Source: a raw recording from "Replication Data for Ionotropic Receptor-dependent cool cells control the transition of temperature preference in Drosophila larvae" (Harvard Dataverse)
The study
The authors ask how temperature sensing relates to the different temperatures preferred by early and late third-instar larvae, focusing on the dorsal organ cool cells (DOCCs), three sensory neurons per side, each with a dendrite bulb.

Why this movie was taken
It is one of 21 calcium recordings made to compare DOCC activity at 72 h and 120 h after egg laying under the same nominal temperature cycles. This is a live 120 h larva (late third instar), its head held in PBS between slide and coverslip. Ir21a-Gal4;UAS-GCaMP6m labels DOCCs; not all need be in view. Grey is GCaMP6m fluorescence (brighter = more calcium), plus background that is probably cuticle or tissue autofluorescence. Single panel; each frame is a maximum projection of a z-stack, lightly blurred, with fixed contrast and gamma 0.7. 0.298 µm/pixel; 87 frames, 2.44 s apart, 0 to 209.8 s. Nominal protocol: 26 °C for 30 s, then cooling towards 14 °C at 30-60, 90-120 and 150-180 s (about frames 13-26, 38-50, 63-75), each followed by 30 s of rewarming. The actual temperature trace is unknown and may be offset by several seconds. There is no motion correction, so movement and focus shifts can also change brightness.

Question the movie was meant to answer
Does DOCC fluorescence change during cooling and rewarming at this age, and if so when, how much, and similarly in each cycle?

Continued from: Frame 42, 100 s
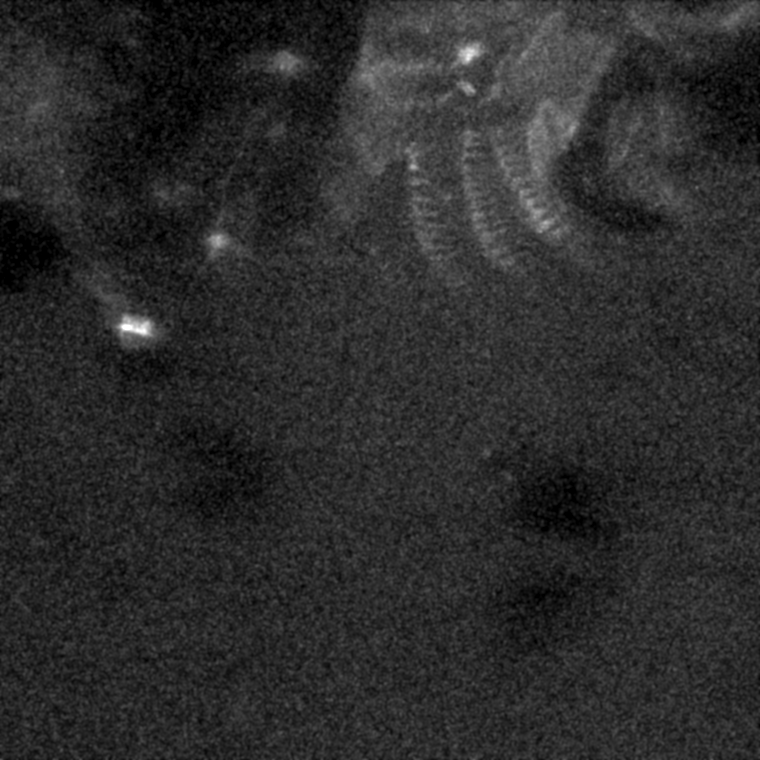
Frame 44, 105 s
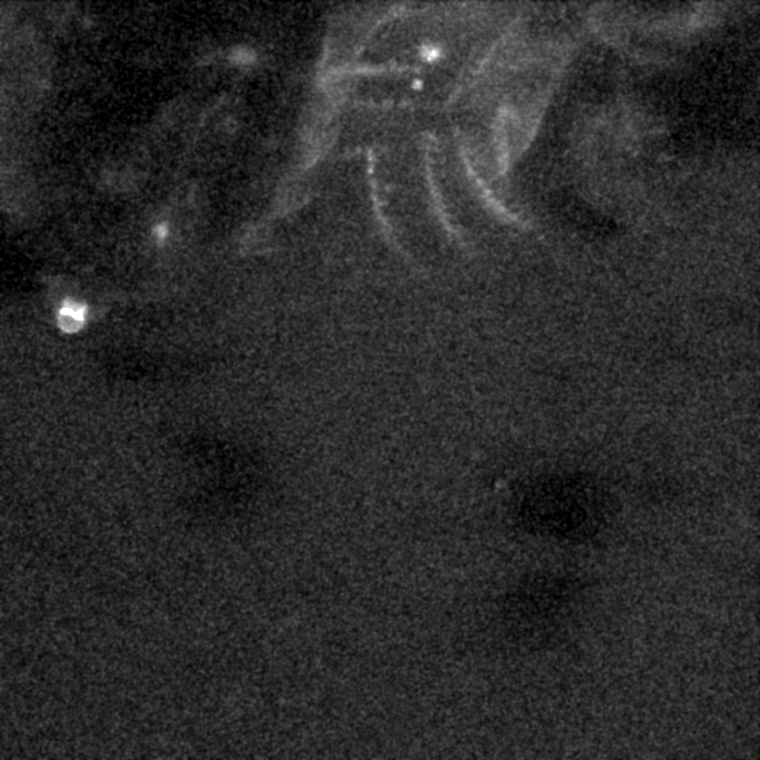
The visible DOCC stays calcium-loaded halfway through the second nominal cooling, with no sign of easing. The soma is slightly elongated at 102 s, probably smeared by movement, and compact again by 105 s at the same overall brightness, while the dendritic bulb is at its brightest of this cycle. The first cycle had already softened about 14 s after nominal onset. Its absence here argues against a fixed adaptation time; a different ramp or the first cycle's head movement may explain the earlier fade.

The head swings sideways over both steps, the tip more than the soma, so the soma–bulb axis rotates slightly while its length holds. The barred tip object regains its rim by 102 s and the oral ridges narrow from toothed bands to thin lines by 105 s, as tilt would produce. The dendrite loses its continuous outline, leaving faint fragments between soma and bulb. The probable second DOCC's diffuse bulb patch and the faint patch beside the soma hold steady, so both cells appear to sustain their response.

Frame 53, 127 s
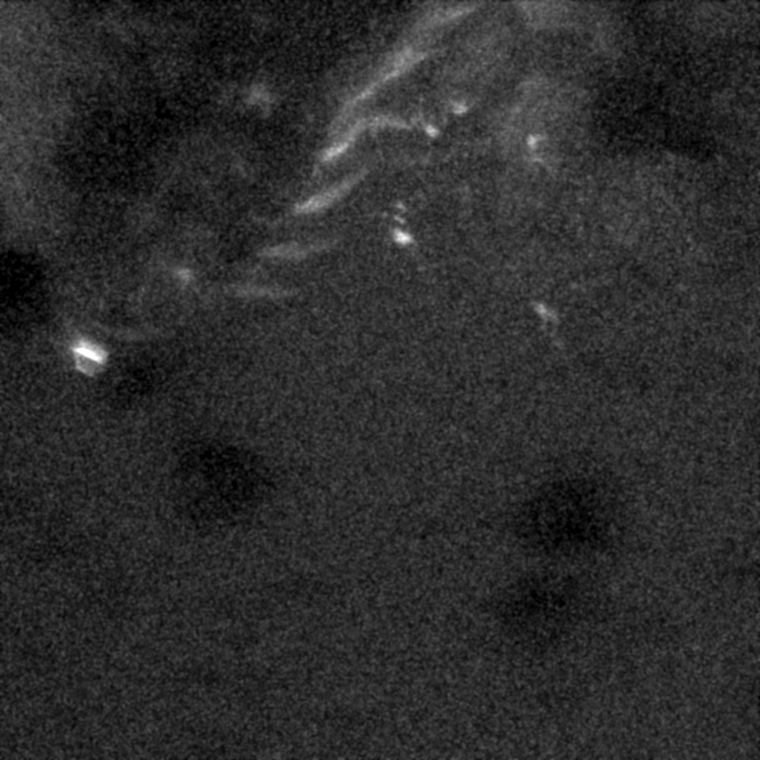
The visible DOCC carries a sustained calcium plateau through the end of the second nominal cooling, then begins to lose it early in nominal rewarming. Its soma keeps about the same brightness to 120 s, softens slightly at 122 to 124 s and drops by about a third by 127 s to a dim, ragged patch. Its dendritic bulb behaves differently: it weakens by about a third from 105 to 112 s, partly recovers by 117 s, then declines steadily and is faint and diffuse by 127 s. Cycle one instead eased in its soma during cooling, so early adaptation does not repeat clearly; the fall on rewarming does, as warming closes the cold-gated channels and pumps clear calcium.

Movement again clouds the last step. The head advances between 122 and 127 s and the barred tip object flares into a sharp bar, much as it did when the neuron faded in cycle one. The bulb's dip at 112 s comes as the tip object also dims, so defocus probably contributes there. Soma-to-bulb spacing holds, so the same cell is followed. The probable second DOCC's patches hold to about 117 s and then fade in step with the first cell.

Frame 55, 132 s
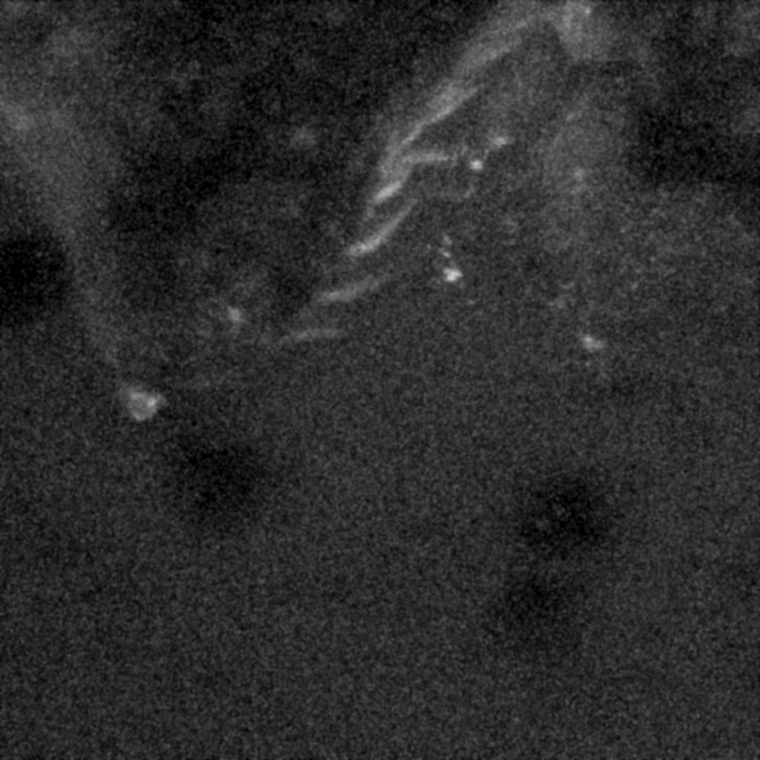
The visible DOCC settles toward rest during nominal rewarming, as expected once its cold-gated current has shut off and clearance outpaces calcium entry. Its soma, already a ragged patch at 127 s, fades a little further at 129 s and remains only a faint smudge above the surrounding tissue at 132 s. The dendritic bulb does not fall with it: it stays weak but gains a slightly more compact core. That could be residual calcium or resting GCaMP6m fluorescence in better focus, and the change is too small to call activity.

The larva swings its head sideways almost as one piece, with soma-to-bulb spacing unchanged. The barred tip object loses its sharp bar and much of its brightness, yet the soma does not recover. The earlier pairing of a sharp tip with a faded neuron therefore breaks down here, which modestly favours genuine calcium loss over defocus alone. No second DOCC response appears.

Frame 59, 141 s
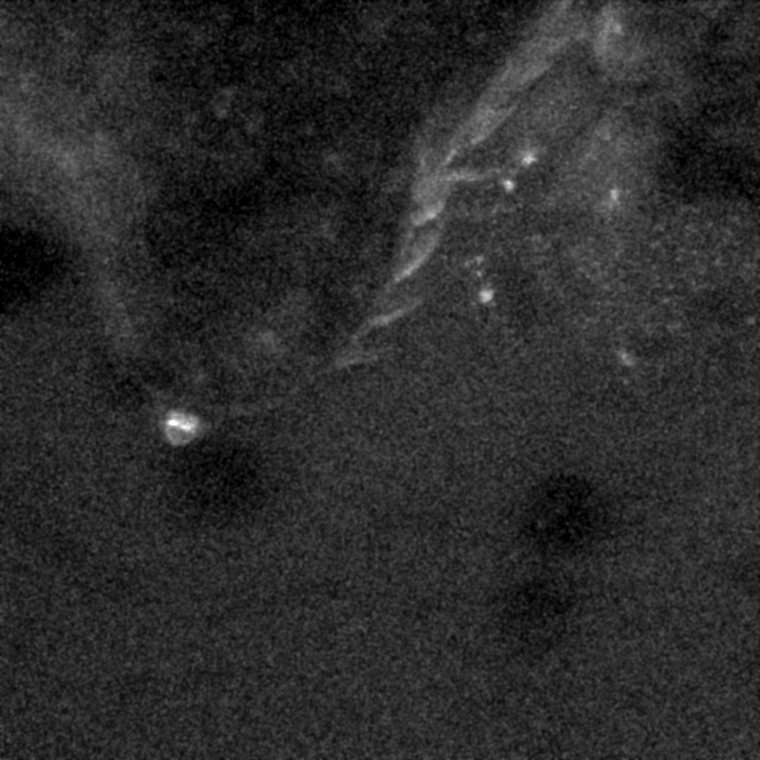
The visible DOCC completes its return toward rest late in the second nominal rewarming, as a cool cell should when its cold-gated current stays shut and pumps keep cytosolic calcium low. Its soma, still a faint smudge at 132 s, is barely separable from tissue by 141 s. Its dendritic bulb, which had kept a compact core, weakens by 137 s and is a diffuse patch at 141 s. The first cycle also ended with both parts of the cell dim, so the fall appears to repeat.

Focus weakens the case for the bulb: the barred tip object regains its sharp, bright bar from 134 s as the bulb fades, restoring the pairing that broke down at 132 s. The soma had largely faded before that sharpening, so its loss is better evidence of falling calcium. The head shifts mainly before 139 s, the tip slightly more than the soma. No second DOCC responds. The third nominal cooling, due at 150 s, starts from this low level.

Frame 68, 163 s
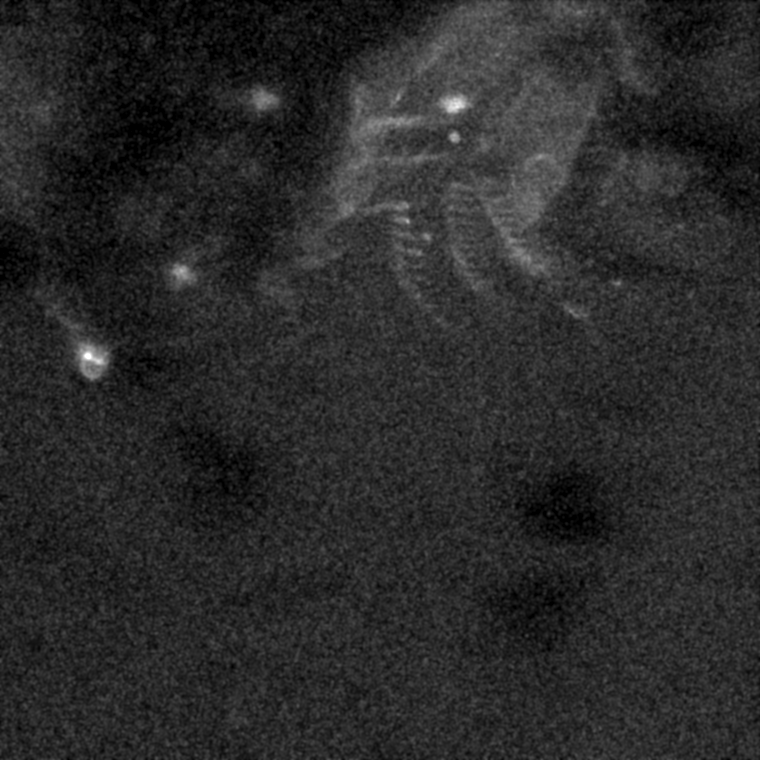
The visible DOCC probably mounts its third calcium response, as renewed cooling should reopen its cold-gated channels. Its soma is only a faint speck through 154 s, then stands out at 156 s, with its dendritic bulb still weak; by 159 s both are bright. At 161 s rapid head movement smears both, but by 163 s they are compact again and still raised. Onset comes about 6 s after nominal 150 s, against about 3 s in cycle two and none in cycle one, so the real temperature cycle may run slightly longer than 60 s. The response now recurs in all three cycles.

Timing favours calcium over focus: the oral ridges emerge by 149–151 s while the soma stays dim, and both soma and bulb brighten before the sharp retraction and sideways swing. The bulb lags the soma by about one frame, as in the second cycle; depth differences within the stack could cause that, so it need not mean the soma responds first. The probable second DOCC's patches also return from about 156 to 159 s.

A spot beside the folded cuticle also brightens, but gradually and with the ridges, so refocusing may explain it. The barred tip object has a faint streak running inward along the line of the head margin, which is probably cuticle, and shows no clear cooling response.

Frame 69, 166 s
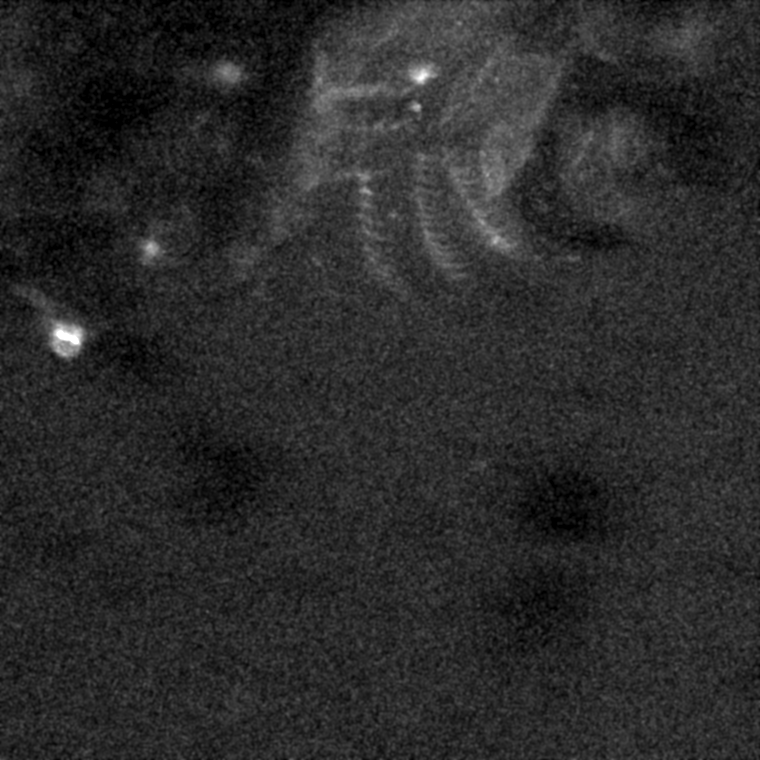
The visible DOCC keeps its calcium raised about 16 s into the third nominal cooling, without a clear gain or loss. Its soma is slightly softer than at 163 s but about as bright overall, while its dendritic bulb stays bright in a smaller, compact core. Entry through cold-gated channels balanced by clearance would give this steady level. Only cycle one had eased by this point after nominal onset, so early adaptation is not a regular feature of this cell.

Tilt could explain the softer outline. The head swings sideways and back nearly as one piece, with soma-to-bulb spacing unchanged. The barred tip object flares into a full, bright bar at the same time, repeating its pairing with a softer neuron. The spot beside the folded cuticle travels with the head and does not brighten further, giving no sign of a cooling response. A faint rounded outline now shows beside the bulb, possibly part of the dorsal organ, though this is a guess.

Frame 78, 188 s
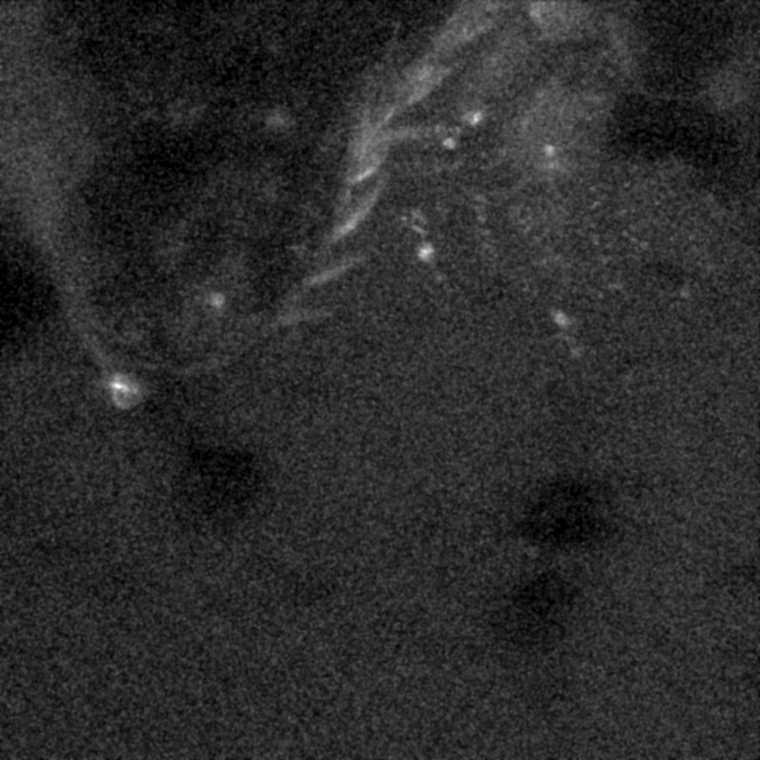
The visible DOCC holds its third calcium plateau to about the nominal end of cooling at 180 s, then starts losing signal as rewarming should close its cold-gated channels and let pumps clear calcium. Its soma and dendritic bulb stay distinct through 181 s with no decline during cooling; the soma is, if anything, brightest at 178 s. A sustained plateau suggests little adaptation of this cell to half a minute of cooling. The soma then softens by 185 s and is faint by 188 s, while the bulb dims but keeps a small core. This fall, within about 5–8 s of nominal rewarming, comes sooner than in cycle one. The probable second DOCC's patches also hold to about 180 s and then fade.

Movement still limits that reading. The head advances and swings sideways from 181 s, with soma-to-bulb spacing unchanged, and may stretch the bulb at 185 s. The barred tip object stays bright to 185 s but dims alongside the neuron at 188 s, so defocus may deepen the last drop. New bright spots among the breaking-up oral ridges are probably refocused cuticle.

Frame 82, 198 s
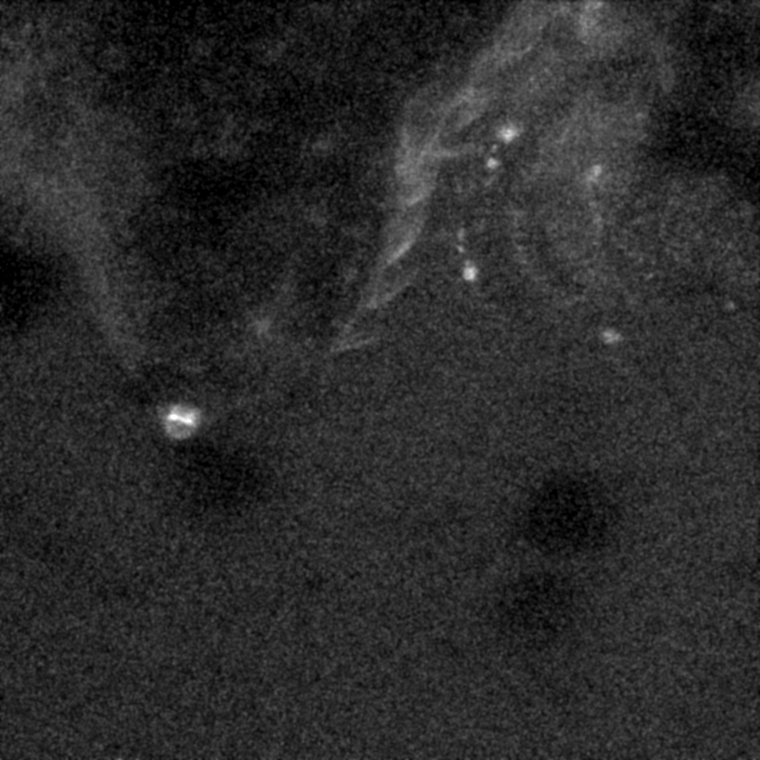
The visible DOCC returns close to rest as the third nominal rewarming proceeds, as expected when its cold-gated channels stay shut and pumps clear the remaining calcium. Its soma, already faint at 188 s, dims again at 190 s and is only a trace above tissue from 193 s. Its dendritic bulb falls more gradually, softening from 190 s and losing its compact core by 198 s. All three cycles have now ended with both parts of the cell dim.

The barred tip object argues both ways about focus. Its bar weakens at 190 s as the soma dims, then sharpens strongly from 193 s while the bulb keeps fading and the head's outline next to it disappears, so tilt may deepen the bulb's loss. The head slides with the tip moving somewhat more than the neuron, and soma-to-bulb spacing holds.

The spot beside the folded cuticle stays bright through rewarming, which supports refocused cuticle over a second responding DOCC.

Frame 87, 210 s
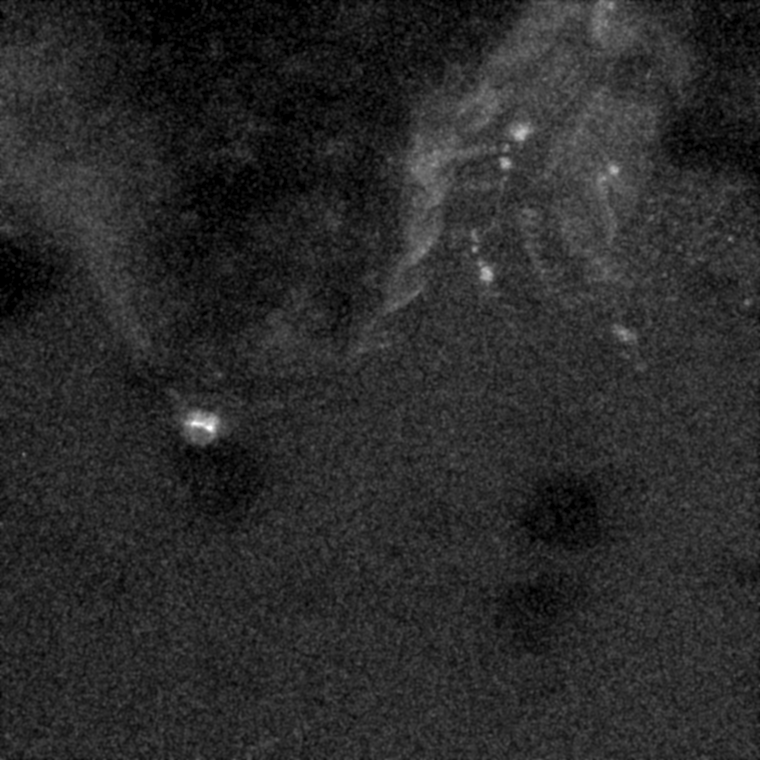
The visible DOCC stays near rest to the end of the recording and the nominal end of the third rewarming, as expected while its cold-gated channels stay shut and clearance keeps calcium low. Its soma is barely separable from tissue, and its dendritic bulb remains a diffuse patch whose weak core comes and goes between frames, with no renewed rise. The head drifts slowly sideways almost as one piece and the barred tip object stays bright, so no abrupt loss of focus accounts for this quiet period.

The spots beside the folded cuticle also stay bright, and a faint thread seems to link some of them. The beads lie where the first oral ridge shows its teeth during cooling, so most are probably ridge cuticle. The brightest could instead mark a sensillum of the ventral organ, which sits between rows of cuticle hairs (PMC12169854), but this is a guess and none shows a temperature response.

Overall, one DOCC rose within about 6 s of each nominal cooling, kept its signal through cooling, then fell on rewarming, and a fainter neighbour probably did the same. Timing repeats broadly; movement and the unknown temperature trace limit comparison of response sizes.

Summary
Dorsal organ cool cells (DOCCs) sense temperature at a dendritic bulb. From other work, cooling opens conductances needing Ir21a, Ir25a and Ir93a, the cell depolarises and calcium rises; warming reverses this. Here one DOCC could be followed throughout as a soma, a bulb and, at times, the dendrite between them. A second, fainter DOCC is probable: a patch beside the soma, a parallel dendrite and a broad bulb appear in every cooling and fade in every rewarming.

The first soma sagged slightly to 27 s, then jumped with its bulb at 29–32 s, reaching about two and a half times its resting brightness. It eased from about 44 s, held a plateau to about 66–71 s, and fell to near rest by 78–85 s. It rose again at 93 s, kept its level to about 120 s and faded by 127–137 s. The third rise came at 156 s, held to about 181 s, and was largely lost by 188–193 s. The cell then stayed dim to 210 s. Cold-gated entry and calcium clearance probably explain this pattern. Easing during cooling was clear in the soma only in cycle one, so adaptation is not established. The larva moved its head throughout.

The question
Yes for direction and timing. DOCC fluorescence rose near each nominal cooling onset (29–32, 93–95 and 156–159 s), stayed raised during cooling, and fell during rewarming (halfway by about 74, 128 and 186 s). Rises came before the head's sharp retraction in each cycle, which argues against focus as the sole cause. Onsets were about 63 s apart and slipped later against the nominal 60 s cycle; sister recordings (two 120 h, one 72 h) slip similarly, so the real temperature cycle is probably longer than 60 s. The second DOCC seemed to rise a frame or two later.

Size can be judged only roughly. Late plateaus of the soma agree within about 20% between cycles, with an extra early peak in cycle one. The resting level did not stay constant: it was more than twice as high at 0–27 s as before cycles two and three, so the relative rise looks smaller in cycle one. Sister recordings share this step down, so it is probably not just focus. Head tilt and depth still affect brightness, the temperature trace is unknown, and one larva cannot show an age difference.

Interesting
1. The larva's posture follows the cycle: the head draws back some 50–70 µm with oral ridges displayed in cooling (51, 98 s) and returns forward with a folded edge in warming (141, 210 s). Dark patches in the surrounding medium shift only 2–3 µm, so the stage is not moving. Retraction begins a few seconds after the calcium rise. This could be temperature-driven behaviour, or a direct effect of cold on muscle or tissue; I am fairly sure of the repetition, not its cause. Test with constant-temperature controls, DOCC silencing and Ir21a mutants.

2. The barred tip object stays bright through warming and cooling. It is under 10 µm across, sits just beyond the bulb, and a similar compact object lies ahead of the bulbs in the 72 h sister recording, so it is probably part of the dorsal or terminal organ's cuticle. The faint streak leading inward from it follows the head margin. I am moderately sure. Test by imaging larvae without Gal4.

3. The second DOCC is weaker and slower than the first. It may be deeper, or it may be the B-type cell, which in other work takes longer to activate on cooling (PMC11459462). Confidence in a second responding cell is fairly high, in its type low. Test with a calcium-independent membrane marker and the original z-stacks.

